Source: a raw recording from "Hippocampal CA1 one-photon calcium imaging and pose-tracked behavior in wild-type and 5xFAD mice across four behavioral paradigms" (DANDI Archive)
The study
A collection of 201 sessions from 47 freely moving mice in open-field and contextual fear tasks, made for asking how CA1 cells represent place, movement, objects and context. Some groups received saline or MK-801; no drug is listed for this recording.

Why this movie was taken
It is one recording of many, not chosen for its content. Wild-type female H07, 8 months, explores a round 98 cm arena with black, white and striped floor sectors, a week after a plain floor. A one-photon miniscope views dorsal CA1 through a GRIN lens; GCaMP6s brightens as calcium rises. Left: fluorescence, fixed contrast. Right: local dF/F above each pixel's 30th percentile, diffuse background removed, black 0 to white +12.9%; field-wide changes show only on the left. The clip lasts 59.43 s, from 74 s into the session; each of 178 frames averages 10 raw frames (about 0.34 s), blurring fast events. Pixels 2.53 µm; rigid motion correction; compression leaves blocky texture. Scored behaviour: centre 0-7.2 and 20.7-23.7 s, otherwise by the wall; striped sector 5.4-6.7 s, black sector 21.8-23.3 s; fastest 22-24 s (23 cm/s), about 1 cm/s from 34 s; rearing bouts between 6.8 and 49.9 s.

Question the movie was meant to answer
Which CA1 cells change their calcium signal, when, and is there any relation to the mouse's position, speed or rearing?

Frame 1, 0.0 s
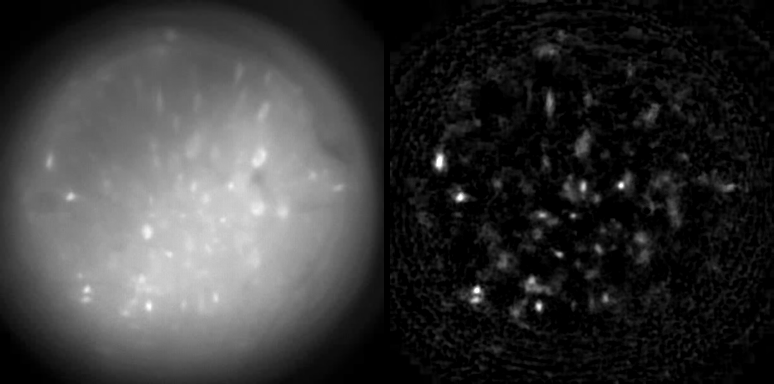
Dorsal CA1 pyramidal neurons, packed in a thin layer beneath the lens, receive input from CA3 and entorhinal cortex while local interneurons keep most of them silent. When one fires a burst, calcium enters through voltage-gated channels and GCaMP6s brightens, then fades over roughly a second or more, so each signal is a slow trace of spiking. In other work, many such cells are place cells, firing in one part of an arena, and some also follow speed or behaviour. Here a mouse re-explores an arena whose floor now carries visual sectors, which could make some cells change their firing.

As the clip opens, with the mouse in the centre, a sparse, scattered set of cells is above its own baseline: two near one side of the lens, a close pair and a neighbour farther round the rim, and a compact cell nearer the middle. Several of the brightest cells in raw fluorescence show little dF/F, so their brightness is probably high resting GCaMP or steady calcium rather than a new transient. Dim, broad patches are probably out-of-focus cells or neuropil. Because these signals may have begun before the clip, one frame cannot tie them to the centre.

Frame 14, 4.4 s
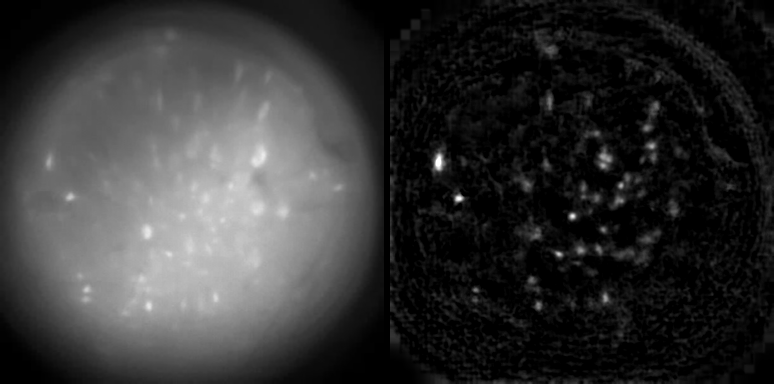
CA1 activity passes from one small group of cells to another while most of the population stays quiet. The close pair near the rim fades gradually over about 4 s, as expected when bursting stops and calcium is cleared, although indicator decay adds to that time. Meanwhile a tight cluster between the middle and the opposite rim rises by 0.7 s, is strongest around 3-4 s, then weakens. A cell near the middle brightens by 1.3 s and stays up. By 3 s neighbours of the cluster have joined, while the compact cell noted at the start dims and then recovers, suggesting renewed spiking.

The two cells at the side of the lens remain bright without any abrupt step, too long for one brief burst. They may keep firing, but a slowly changing resting brightness would look the same.

The mouse is scored as central throughout, before the listed rearing bouts, so "centre" alone cannot explain the turnover. Finer position, heading, speed or internally generated sequences could.

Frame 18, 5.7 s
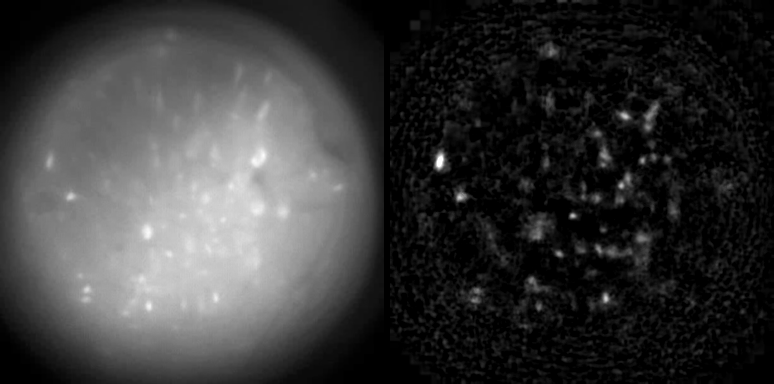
CA1 keeps recruiting small groups briefly. Between 4.4 and 4.7 s, neighbouring cells in a short row between the middle and the rim brighten together, then fade by 5.7 s. That fast rise and slower fall fits a short burst followed by calcium clearance and indicator decay. Their near-simultaneous onset suggests shared input, though overlapping out-of-focus light could exaggerate it.

Farther toward the rim, an elongated source strengthens gradually from 5.0 s, and a compact cell beside it switches on only at 5.7 s. The compact cell near the middle weakens, and the two persistent cells at the side of the lens now diverge: one stays strong while its partner dims, so they need not share a drive.

The mouse enters the striped sector at 5.4 s. The row was active before that, so the stripes cannot have started it. The last cell's onset does follow entry, but one coincidence cannot separate floor pattern from position or heading.

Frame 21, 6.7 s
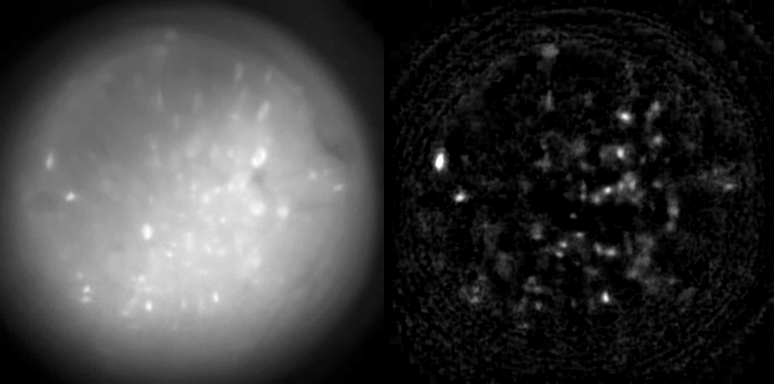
CA1 adds further cells one after another while the mouse is on the striped sector, rather than turning on one group at entry. The compact cell that switched on at 5.7 s climbs through 6.0-6.4 s, then eases slightly, while the elongated source beside it fades. At 6.4 s a cell nearer the middle turns on and strengthens by 6.7 s. Another joins at the same time, filling the gap between already active neighbours. These rises over one or two frames suggest new bursts, with calcium entering faster than it is cleared.

Part of the short row brightens again at 6.0-6.4 s, so at least one of its cells probably fired again. The dimmer cell at the side of the lens also recovers while its partner stays high. Meanwhile the compact cell near the middle keeps fading.

Staggered onsets would fit place cells along a path, but also internally generated sequences. All precede the rearing scored from 6.8 s, though movement leading up to it could contribute.

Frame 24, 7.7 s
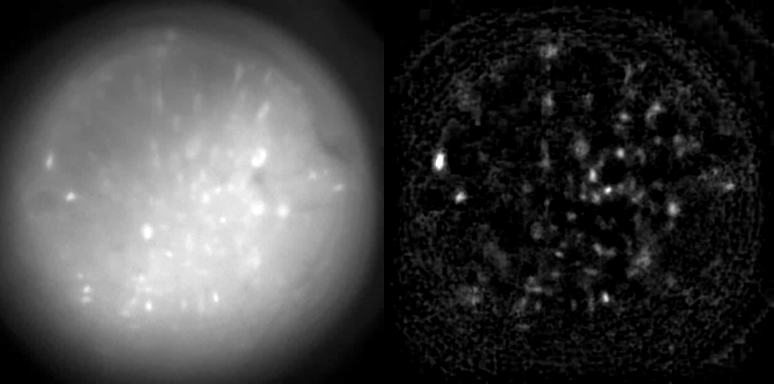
CA1 activity shifts again as the mouse leaves the stripes (6.7 s), begins the first scored rearing bout (6.8 s) and crosses from centre to wall (7.2 s). A cell beside the mid-field cluster is newly visible at 7.1 s, is strongest at 7.4 s and has eased slightly by 7.7 s, which fits a short burst of spikes. Nearer the rim, a faint source becomes a distinct compact cell at 7.4 s and stays up.

The whole field also brightens: raw fluorescence is almost a fifth higher at 7.7 s than at 5.0 s, as speed reaches 14 cm/s. Summed neuropil and out-of-focus activity could produce this, but blood flow or focus could too.

Meanwhile the compact cell recruited at 5.7 s declines steadily, and the one that joined at 6.4 s dims more slowly. Several of the cluster's neighbours and the short row also weaken, so their firing has probably slowed. The cell that filled the gap stays bright after the stripes are left, so its signal does not simply follow the floor pattern, although slow indicator decay may help.

The new onsets fit rearing, approach to the wall, faster movement or a new place field, and these overlap too closely to separate.

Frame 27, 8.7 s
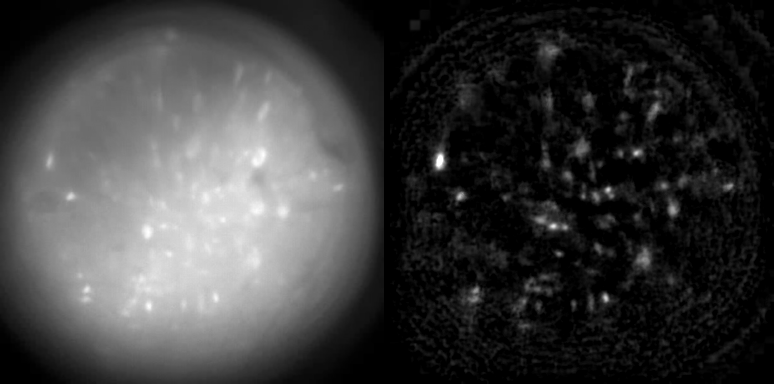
CA1 hands activity to another small set of cells now that the mouse is at the wall. At 8.4 s, a compact cell switches on beside one that is fading, and it stays up at 8.7 s. In the same frame, a group on the other side of the middle begins to rise as a faint, diffuse patch. By 8.7 s it has sharpened into two bright neighbouring cells with a weaker elongated source alongside, as expected if calcium is building during continued bursts. Some of the patch's diffuse light is probably neuropil or deeper cells.

Two cells near the middle that were bright at 7.7 s decline steadily, consistent with firing having stopped. A third dims, then partly recovers by 8.7 s, perhaps with a new burst.

These onsets come over a second after the mouse reached the wall, so arrival alone is a poor trigger. A place field farther along its path, rearing or an internal sequence all remain possible. The brighter side cell stays high throughout, again with little relation to the centre-wall change.

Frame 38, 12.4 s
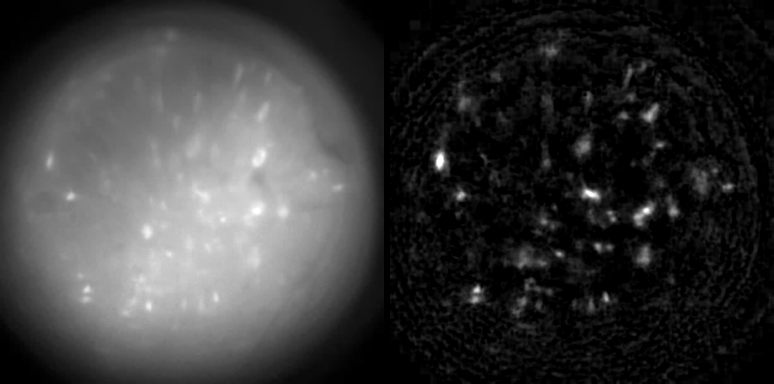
CA1 passes activity through several small groups while the mouse stays by the wall, so wall occupancy alone cannot explain the turnover. The two neighbours that were building at 8.7 s peak around 9.4 s and are nearly gone by 11.1 s, as expected once bursting stops. On the other side of the middle, a spot appears at 9.4 s, and by 10.7 s a second, touching cell has come on abruptly beside it. The pair holds through 11.1 s before easing, so firing was probably sustained.

Two distant cells, one on either side of that pair, are both bright by 10.1 s and fade over the next two seconds. One of them is the cell that first came on just after striped-sector entry at 5.7 s. It now fires as strongly by the wall and off the stripes, so the floor pattern is not needed to drive it. At 12.4 s an elongated source near the middle appears abruptly, probably a fresh burst.

The close rim pair that faded early in the clip sharpens again by 12.4 s. Its return at the wall argues against simple centre coding. The raw background sinks steadily as the mouse slows to about 3-4 cm/s, perhaps from less neuropil activity, though blood flow or focus could contribute.

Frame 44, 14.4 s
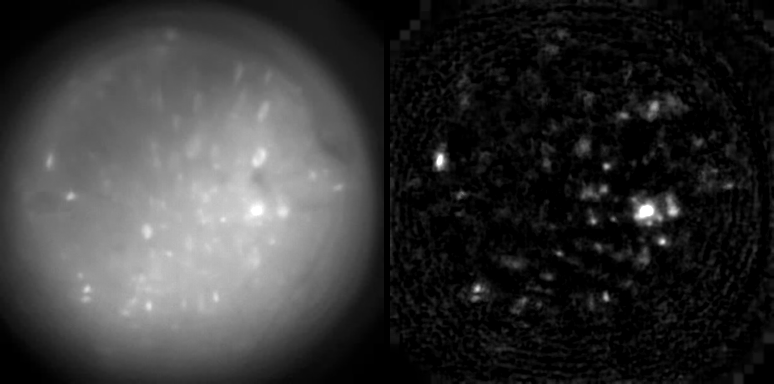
One CA1 cell between the middle and the rim, on the far side from the persistent side cell, now dominates activity. It is the cell that joined the touching pair at 10.7 s: after easing, it climbs again from 12.4 to 13.1 s and is still very bright at 14.4 s, so it probably keeps firing rather than giving one burst. Its partner brightens with it, then fades, leaving a rounder spot. The glow around it at 14.1 s may be scattered light, so the adjacent cell that strengthens from 13.4 s could be partly contaminated, though its separate outline suggests activity of its own.

Two compact cells, well apart, switch on together at 13.1 s, and a third flares at 13.4 s. The third is the cell that came on after stripe entry and again at 10.1 s, now firing a third time, again off the stripes. All three weaken by 14.4 s, as expected after short bursts. The elongated cell near the middle decays from 12.4 s, and the rim pair weakens.

The mouse stays by the wall at 3-4 cm/s with no rearing scored, so a place field there or an internal sequence could drive these cells, but running and rearing are poor explanations.

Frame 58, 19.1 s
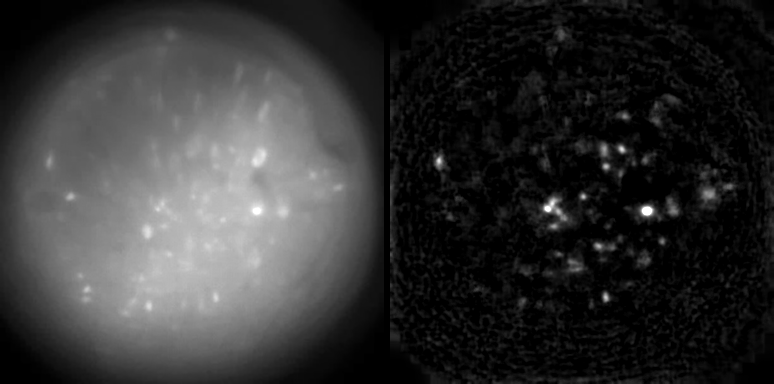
CA1 keeps one cell strongly active while groups around it take turns. The dominant cell stays at the display ceiling for the whole interval, far longer than GCaMP6s decay after one burst, so it is probably still firing. Its neighbour dims slowly and the surrounding glow shrinks, supporting some scattered light in that glow.

Several cells between the middle and the rim build up from 16.1 s. Two lead at 16.8 s, others strengthen by 17.5 s, and most are fading by 19.1 s. This staggered recruitment suggests related input reaching each cell at a different time. A second small group also rises by 16.1 s and outlasts that peak. Both build-ups begin before the rearing bout scored from 17.1 s.

Between 18.5 and 19.1 s a tight cluster near the middle switches on abruptly. Its separate spots in raw fluorescence suggest several cells bursting together. The persistent side cell weakens gradually along with its neighbour and the rim pair, which could be tapering firing but also a shared drift in focus or baseline.

The mouse is by the wall and slow, and the cluster's onset falls inside the rearing bout but well after its start, before centre entry at 20.7 s. Rearing, finer position or an internal sequence could explain it.

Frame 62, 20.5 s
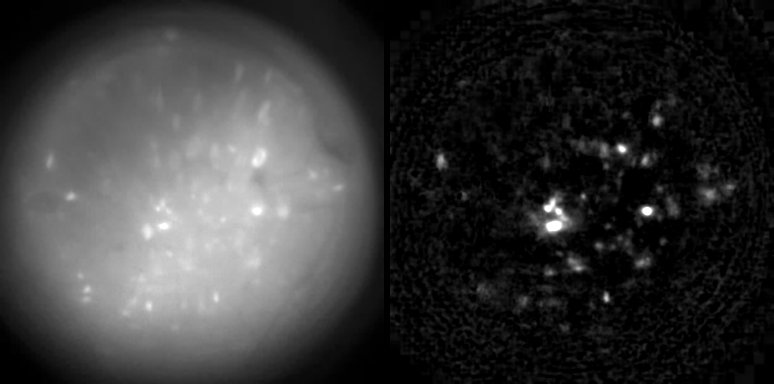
CA1 concentrates its strongest activity in the tight cluster near the middle, where the cells join in succession. One cell that was faint at 19.1 s climbs steeply by 19.8 s and keeps strengthening to 20.5 s, emerging as a distinct bright cell in raw fluorescence too. It lies at the position of the brighter of the two neighbours that peaked near 9.4 s, so it is probably the same cell firing again. A climb sustained over more than a second suggests repeated bursts adding calcium faster than it is cleared. Its neighbours stay high, and one sharpens from 19.5 s. The widening glow is probably scattered light, perhaps with active neuropil.

Elsewhere, a cell toward the rim switches on at 19.5 s and another nearby at 19.8 s. In a neighbouring trio, one cell strengthens while the other two fade, so proximity does not impose common firing. The long-dominant cell stays bright but eases slightly, perhaps as its firing slows.

The build-up lies almost wholly within the rearing bout scored to 20.3 s, and precedes centre entry at 20.7 s and the fastest run from 22 s. Rearing, a place field near the wall, preparation to move or an internal sequence could drive it, but not arrival in the centre.

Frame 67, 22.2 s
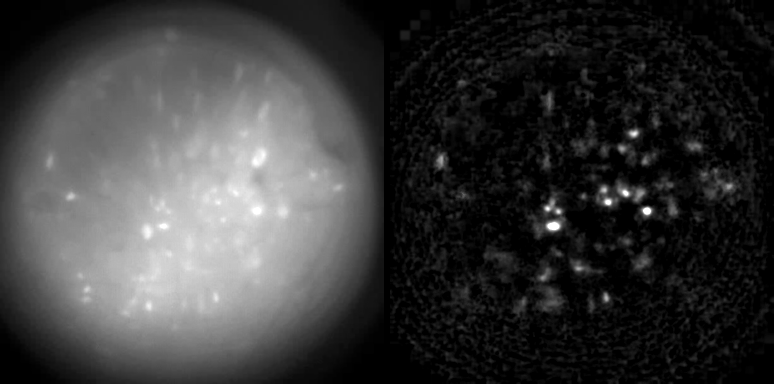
CA1 recruits a new group of neighbouring cells just as the mouse enters the centre, while the tight cluster near the middle winds down. Three cells lying between that cluster and the long-dominant cell are faint at 20.8 s and distinct by 21.2 s. They stay up through 21.8 s and ease slightly by 22.2 s, which fits a short period of shared bursting. A cell nearer the rim also switches on at 21.2 s, as its previously bright neighbour fades.

In the cluster, the smaller cells dim steadily and the glow contracts, as expected when firing slows and calcium is cleared. The strongest cell outlasts them, so it probably fired longer or more intensely. The dominant cell remains active. Raw fluorescence across the whole field starts to climb from 20.8 s, as the mouse begins to move faster.

The new onsets follow centre entry at 20.7 s and fall inside a rearing bout scored from 20.6 to 21.7 s. They precede both the black sector (21.8 s) and the fastest run (from 22 s), so neither of those started them. Rearing, a place field along this path or acceleration could have done so, but one crossing cannot separate these.

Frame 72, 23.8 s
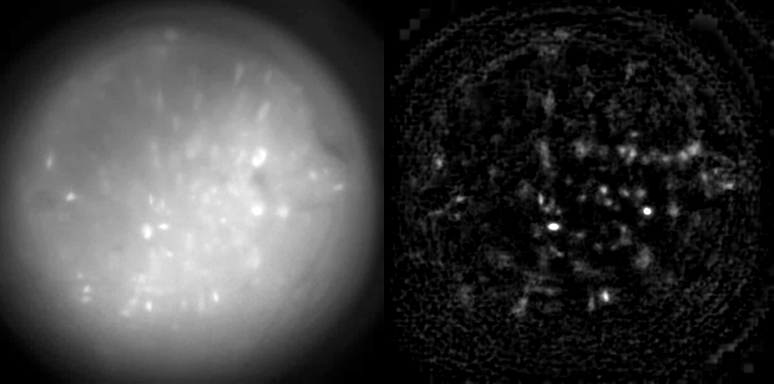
CA1's whole field brightens during the mouse's fastest run, but its resolved cells do not switch on together. Raw fluorescence rises steadily across the lens, about 15% above its level at 20.1 s by 23.8 s, much as it rose with the 14 cm/s movement around 7 s. Summed neuropil and out-of-focus activity could cause this; running-linked blood flow or focus change could too.

Among resolved cells, the group recruited at centre entry winds down. A source nearest the long-dominant cell strengthens at 22.5 s, stays up at 22.8 s, then fades as its neighbours dim. This fits bursts ending at slightly different times, followed by calcium clearance. The compact cell nearer the rim fades too. The strongest cell of the old cluster and the dominant cell both stay bright through the black sector and beyond it, so neither tracks that floor or running alone. A cell low in the field brightens gradually from 22.8 s, perhaps with renewed spiking or simply with the field.

Toward the rim, a diffuse source builds from 22.8 s and stretches into a chain by 23.8 s. It could be neuropil or out-of-focus cells, but it lies beside a dark edge in raw fluorescence, where residual motion during running could mimic activity.

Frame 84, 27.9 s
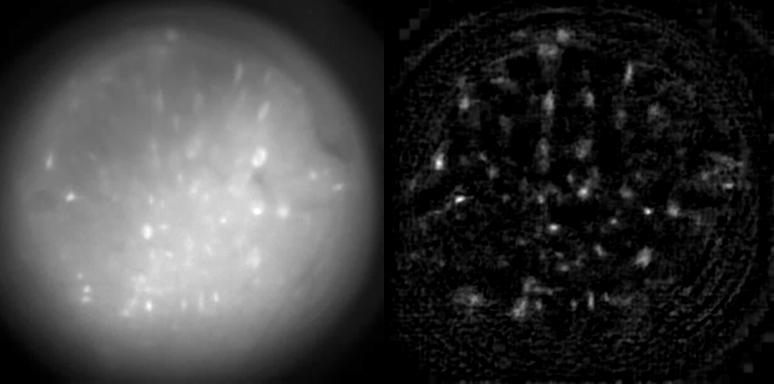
CA1's two most active cells wind down together after the mouse returns to the wall. The long-dominant cell and the last strong cell of the old cluster dim steadily from about 24.5 s yet remain visible at 27.9 s. That decline, slower than indicator decay after a single burst, suggests firing tapers rather than stops. Both outlast the run, so speed alone does not set their activity.

The field-wide fluorescence that rose with the run peaks at about 24.2 s, then sinks slowly as the mouse slows to 5-6 cm/s. It therefore follows speed with a lag, as slow indicator decay or blood flow would both produce.

The low cell that brightened during the run fades by about 26 s. The rimward chain mostly vanishes by 25.2 s, which favours residual motion for part of it; its inner end fades more slowly, more like calcium clearing from real cells.

New activity is modest: two small neighbours beside the dominant cell sharpen at 25.9 s and then weaken, and a cell near the middle rises at 27.9 s. Many elongated sources toward one edge also strengthen gradually as the raw background dims, so a focus or background shift may contribute alongside real firing.

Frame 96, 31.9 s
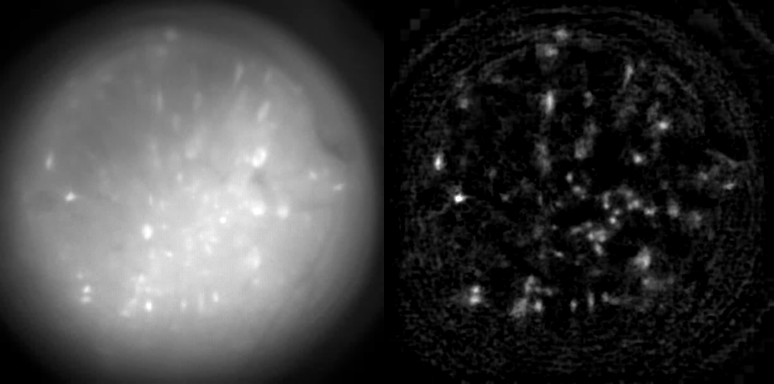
CA1 shifts from a few isolated cells to a broader burst of recruitment between the middle and the rim. First, the long-dominant cell, or one touching it, brightens again strongly at 28.5-29.2 s beside a dimmer neighbour, then declines from 30.6 s. The mid-field cell that rose at 27.9 s fades and small neighbours come up beside it. An elongated source switches on at 31.2 s, and by 31.9 s roughly ten small, separate sources form a loose patch around it. Two compact cells farther out join at 31.2 and 31.9 s.

Raw fluorescence rises diffusely around this patch and across the rest of the lens, and several edge sources strengthen with it. Shared input may reach many cells and their neuropil together, although overlapping light, blood flow and focus could add to the glow.

The mouse remains by the wall and is speeding up, from 5 cm/s before 30 s to 10-12 cm/s, with no rearing scored. Faster movement or a place field on this stretch of wall could therefore contribute; slowing down and rearing do not fit.

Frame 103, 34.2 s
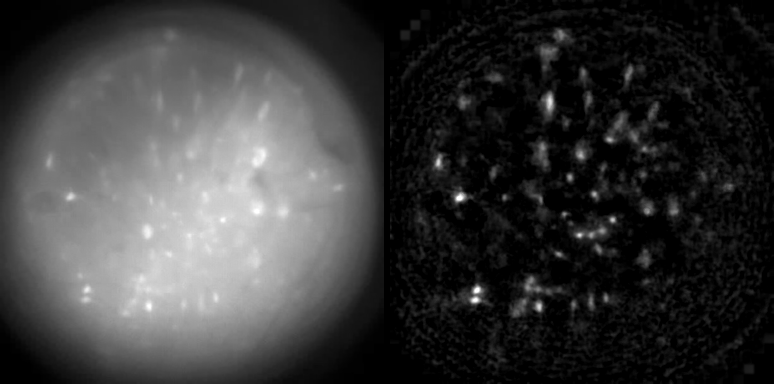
CA1's broad recruitment breaks up into a short relay among neighbouring cells as the mouse ends a 12 cm/s movement. One cell inside the patch strengthens at 32.2 s and leads through 32.9 s while the small sources around it fade, so it probably kept firing after their bursts ended. Two touching cells nearby then become prominent at 32.9 s, and a third extends their row by 33.9-34.2 s. A separate compact cell is bright at 33.2-33.6 s but already weaker by 34.2 s, consistent with a brief burst. These staggered onsets suggest that excitation and local inhibition let only a few cells fire at once, though neither is seen directly.

The two compact cells recruited farther out also fade, while a diffuse source with a sharper end rises near them at 33.9 s.

Raw fluorescence across the field peaks near 33 s and has dropped by about a tenth by 34.2 s, a third rise and fall matching movement. The close rim pair, which brightened as the field rose, is still near its strongest, so background subtraction may exaggerate it. The relay begins while the mouse is still moving, so sustained near-immobility did not start it; deceleration or an internal sequence could have.

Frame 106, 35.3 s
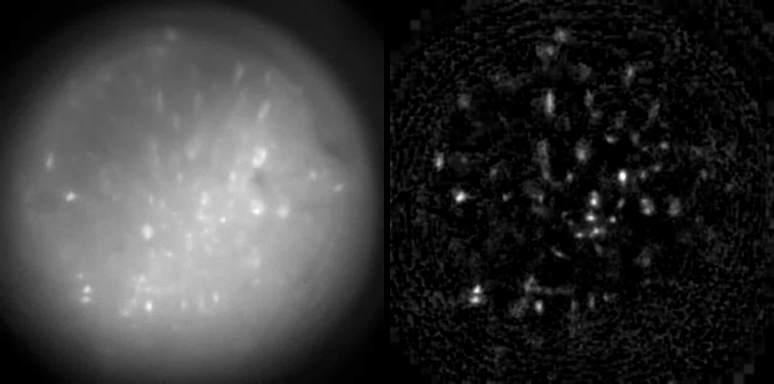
CA1 keeps recruiting individual cells after the mouse has slowed to about 1 cm/s, so running is not needed for these onsets. A compact cell between the row and the rim is almost absent at 34.2 s, bright at 34.6 s and still bright at 35.3 s. That abrupt rise fits a burst of spikes, while the plateau could be continued firing or slow indicator decay.

The relay then moves just beyond the row. At 34.9 s one cell switches on beside it and another, faint before, strengthens; both are brighter by 35.3 s as part of the row dims. They probably receive related input at slightly different times. The diffuse source with a sharper end fades, leaving mainly its compact tip. Meanwhile the field-wide fluorescence keeps falling, so single-cell onsets and the diffuse signal now move in opposite directions.

In other work, CA1 cells fire in brief ripple-associated bursts during immobility. That could contribute, but 0.34 s averaging cannot resolve ripples, and a local place field remains possible; no rearing is scored here.

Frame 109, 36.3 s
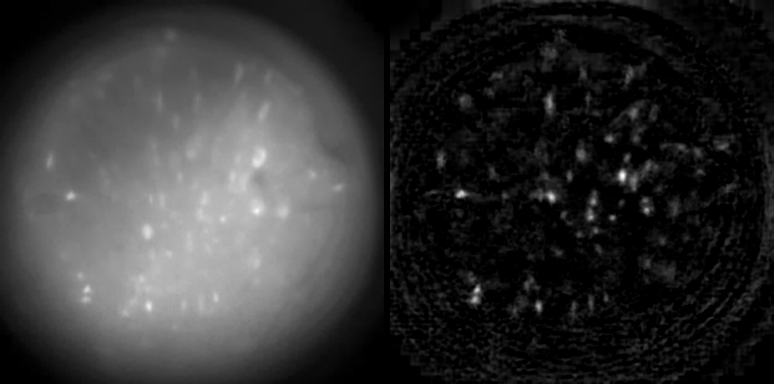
CA1's relay near the middle winds down while one cell farther across the middle switches on. The row and the cells that had just joined beyond it dim gradually from 35.3 to 36.3 s, consistent with bursting having slowed or stopped and calcium being cleared. The compact cell that appeared at 34.6 s remains bright with only slight easing, so it probably kept firing as the row declined.

The new cell is indistinct through 35.9 s but clear at 36.3 s, and a matching spot appears in raw fluorescence, which favours a fresh burst of spikes. The fainter smear beside it is less certain: the background dims and curved edge patterns appear in the same frame, so slight motion or focus change could contribute. The same caution applies to diffuse patches growing beside the compact cell from 35.9 s.

The mouse is still at about 1 cm/s by the wall, so this onset again needs no running. It comes in the very frame in which a rearing bout is scored to begin (36.3 s), which makes rearing a candidate, though one coincidence cannot exclude an internally generated burst.

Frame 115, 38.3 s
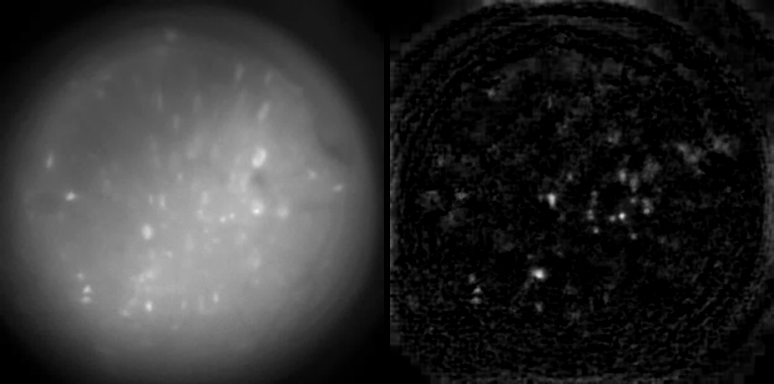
CA1 hands activity between single cells while the mouse, nearly still by the wall, is scored as rearing throughout this interval after 36.3 s. The cell that had just switched on across the middle climbs to 36.6-37.3 s and then dims. That peak, held for several frames before a gradual fall, suggests more than one burst followed by calcium clearance. A pair beyond the row strengthens at 36.9-37.3 s and fades by 38.3 s; one of the two lies where the long-dominant cell was, so it is probably that cell firing again. The compact cell from 34.6 s now declines steadily.

Two small neighbours then take turns: one is distinct by 37.3 s, the other appears at 37.9 s and overtakes it by 38.3 s. Their staggered onsets suggest separate firing rather than shared glow. At 38.3 s an isolated cell toward the lower rim flares abruptly, with matching brightening in raw fluorescence, so it probably fired a strong burst.

Field-wide fluorescence has dropped by about a quarter since 33 s, when movement ended, and the rim pair and many edge sources fade with it, so background or focus probably shapes those. The onsets are spread through the rearing bout rather than locked to its start; rearing or internally generated bursts could drive them, but changes in speed could not.

